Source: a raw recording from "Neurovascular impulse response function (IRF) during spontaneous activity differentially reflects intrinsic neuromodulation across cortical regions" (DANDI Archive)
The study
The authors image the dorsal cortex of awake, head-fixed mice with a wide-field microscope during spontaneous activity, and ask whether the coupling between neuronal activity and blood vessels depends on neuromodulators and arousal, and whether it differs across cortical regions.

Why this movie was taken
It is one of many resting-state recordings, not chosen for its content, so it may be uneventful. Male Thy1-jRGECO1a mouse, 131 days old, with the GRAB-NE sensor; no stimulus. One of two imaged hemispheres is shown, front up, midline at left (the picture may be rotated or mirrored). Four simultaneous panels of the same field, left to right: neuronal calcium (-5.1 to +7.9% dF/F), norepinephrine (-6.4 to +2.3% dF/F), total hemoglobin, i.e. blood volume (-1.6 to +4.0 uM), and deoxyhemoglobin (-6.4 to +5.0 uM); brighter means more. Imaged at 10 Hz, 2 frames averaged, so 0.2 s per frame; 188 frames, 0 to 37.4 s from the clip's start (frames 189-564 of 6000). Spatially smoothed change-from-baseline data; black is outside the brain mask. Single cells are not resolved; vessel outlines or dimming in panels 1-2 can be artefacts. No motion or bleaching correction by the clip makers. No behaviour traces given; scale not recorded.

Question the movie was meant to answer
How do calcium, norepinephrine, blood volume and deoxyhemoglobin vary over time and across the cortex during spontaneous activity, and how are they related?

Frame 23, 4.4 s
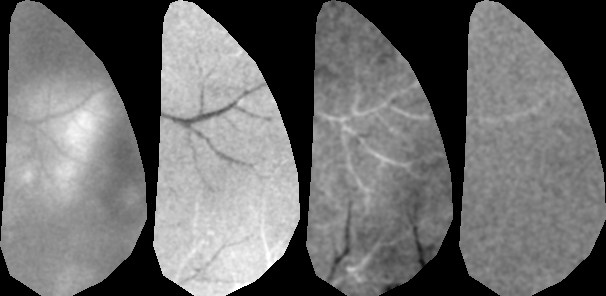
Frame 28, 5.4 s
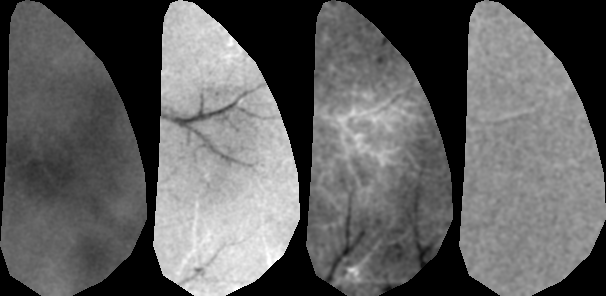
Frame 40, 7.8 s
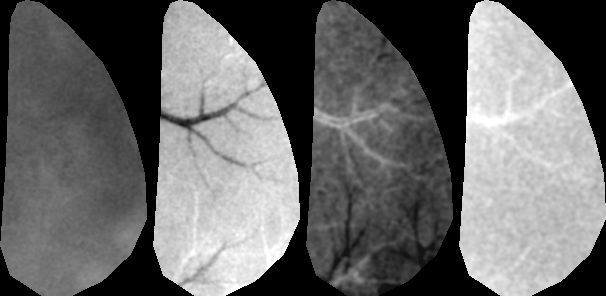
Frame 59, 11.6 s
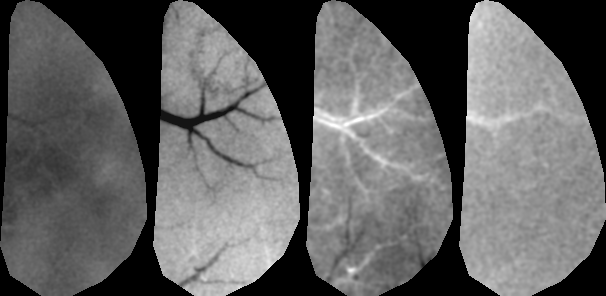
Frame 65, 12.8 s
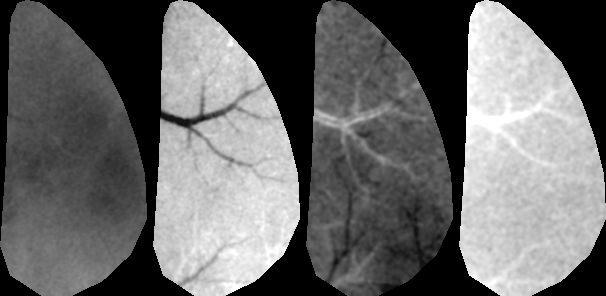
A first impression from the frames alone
Two classes of vascular response: local fine mesh, or recruitment of the whole pial arterial tree. Seen: after the first burst (4.2 to 4.4 s) only a fine local mesh fills at 5.2 s, and no large lateral trunk appears. After the second (24.0 to 25.2 s) thick winding trunks from the lateral margin and posteromedial cortex fill together by 25.2 s and cross quiet cortex. The modest activation of 33.4 s gives an intermediate mesh at 34.4 s. Known: dilation can be conducted upstream along endothelium to feeding arteries. Inference: feeder recruitment may have a threshold in burst duration or area, or require an arousal or movement signal. With three events a graded response is equally possible.

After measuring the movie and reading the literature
One artery tree, weakly or strongly filled
In one mouse recording, a small burst of brain activity seemed to fill only fine vessels and a bigger one the whole surface artery tree, but 14 of 21 pieces of that tree also filled weakly after the small burst, so this looks like one network responding by different amounts; why the amounts differ is untested.

What cannot be tested comes first: there are three events, no behaviour traces and no full recording, so neither a burst-size rule nor movement can be established.

Blood supply to active cortex depends on dilation of arterioles and of the surface arteries that feed them. The first reader saw a small burst fill a fine mesh, a larger one fill the whole arterial tree, and suggested a recruitment threshold. The contrast is real to the eye, but it is not two vessel classes. Of the first burst's mesh pixels, 463 of 868 lie on the later tree. The trunks also brighten after the first burst, by 0.20 uM laterally and 0.33 centrally, beyond all 115 and 200 displaced masks; after the second they reach 1.09 and 0.94. With arteries drawn from another recording of the same mouse, 14 of 21 segments rise after the first burst and 20 of 21 after the second. Seven did not rise detectably in the first.

Several measurements oppose simple scaling. In an unclipped frame of the second burst, mesh and background match the first burst but trunks are 1.5-2 times higher. At matched local calcium, segments gain 0.35 and then 0.82 uM. A calcium response function under-predicts trunks. A bent relation to background blood volume beats a straight line in 6 of 9 tests, though a sharp step loses in 9 of 9. Territory may explain some of this, as the first burst lay mostly over anterior branches. The surrounding blood-volume rise of the first burst depends on baseline. A larger calcium episode at 26-28.8 s added little, and the 33.4 s event is a nearly uniform hemisphere-wide rise.

Strong filling of the tree with a large burst repeats in 1 of 2 same-mouse movies: 24028 yes, 24010 weakly. The other three movies do not test it.

Could processing have made it? Clipping to the display ceiling flattens the second burst (78% of mesh pixels) and smoothing blurs fine vessels, but trunks already differ before clipping. A 37 s excerpt makes two bursts look like two categories.

I conclude that, in this mouse, one arterial network fills weakly or strongly (about 0.6). The cause is inferred: local drive plus a wide component that may reflect movement or arousal. Conduction is plausible, but no delay with distance was found. The nearest paper opened, PMC12337775, already shows long-range pial dilation around focal activity in awake mice; retrograde haemoglobin spread and wide locomotion responses are also published. The source paper was not found. Only this single spontaneous example is left as new.

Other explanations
(a) Conducted dilation into feeders, graded: known biology, probably contributes, 0.5 (not exclusive). For: E2 contrast greatest where local calcium is lower (rho -0.48, n=21, partly clipping). Against/unresolved: half-rise mesh 24.6, central 24.8, lateral 25.0 s (mesh time affected by clipping), but crossing time does not rise with distance (rho -0.20, p=0.28; +0.30, p=0.10).
(b) Sharp threshold in burst duration or area: 0.07. Against: E1 fills 14 of 21 segments and E4, with weak calcium, 19 of 21; step worse in 9 of 9 tests; similar burst in 24010 recruits weakly; third episode adds little. For: trunk excess over mesh in E2; 3 events cannot exclude it.
(c) Movement/arousal-driven wide dilation explains most of E2: 0.45 (overlaps best). For: wide rise, matched-calcium excess. Against/untested: no behaviour record.
(d) Territory: E1 lies mostly over anterior branches, the posterior trunk feeds tissue strongly active only in E2; contributes, 0.5. It could explain the trunk-to-mesh difference, since the mesh was defined at the E1 focus. Against as sole cause: matched-calcium segments differ.
(e) Pure motion or display artefact: 0.05. Against: lasts seconds, same arteries in 24028, trunks differ before clipping.
(f) NE gating: cannot tell; the NE signal mirrors HbT (r -0.57), so haemoglobin absorption is not excluded.

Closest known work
NEAREST: PMC12337775 (opened, passages): in awake mice focal visual activity dilates pial arteries over >1 mm, decaying with distance, through endothelial gap junctions, seen also with widefield HbT. Same: tree-wide artery HbT around a cortical focus. Differs: evoked; the passages read give spatial decay, not dependence on burst size. Left as new: only a single-recording example with spontaneous bursts of two sizes.
PMC7481125 (opened, passages): retrograde spread of total haemoglobin to upstream pial artery, about 1.6 mm/s, awake mice. Differs: sensory stimulus.
PMC9010417 (opened, passages): spontaneous locomotion raises HbT over a slightly wider area than whisker stimulation and adds about linearly. Differs: behaviour measured.
PMC9780254 (opened, passages): 30 s but not 5 s stimulation recruits an extra astrocyte-dependent late dilation. Differs: far longer than these 1-2 s bursts.
PMC7556878, PMC11931294 (abstracts only): locomotion-driven vascular responses.

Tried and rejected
Two vessel classes: rejected by overlap, shifted-mask nulls and segment counts. Selection bias: independent mask. Baseline choice: vessel contrast holds, surrounding HbT does not. Clipping as the sole source of the E1/E2 trunk difference: rejected by unclipped frame 125. Motion estimate: channels disagree. Delay with distance: no significant trend at 0.2 s per frame. Calcium response functions: time constants at bounds, rough guide only. Step versus line versus hinge: step worst of the two simple models in 9 of 9.

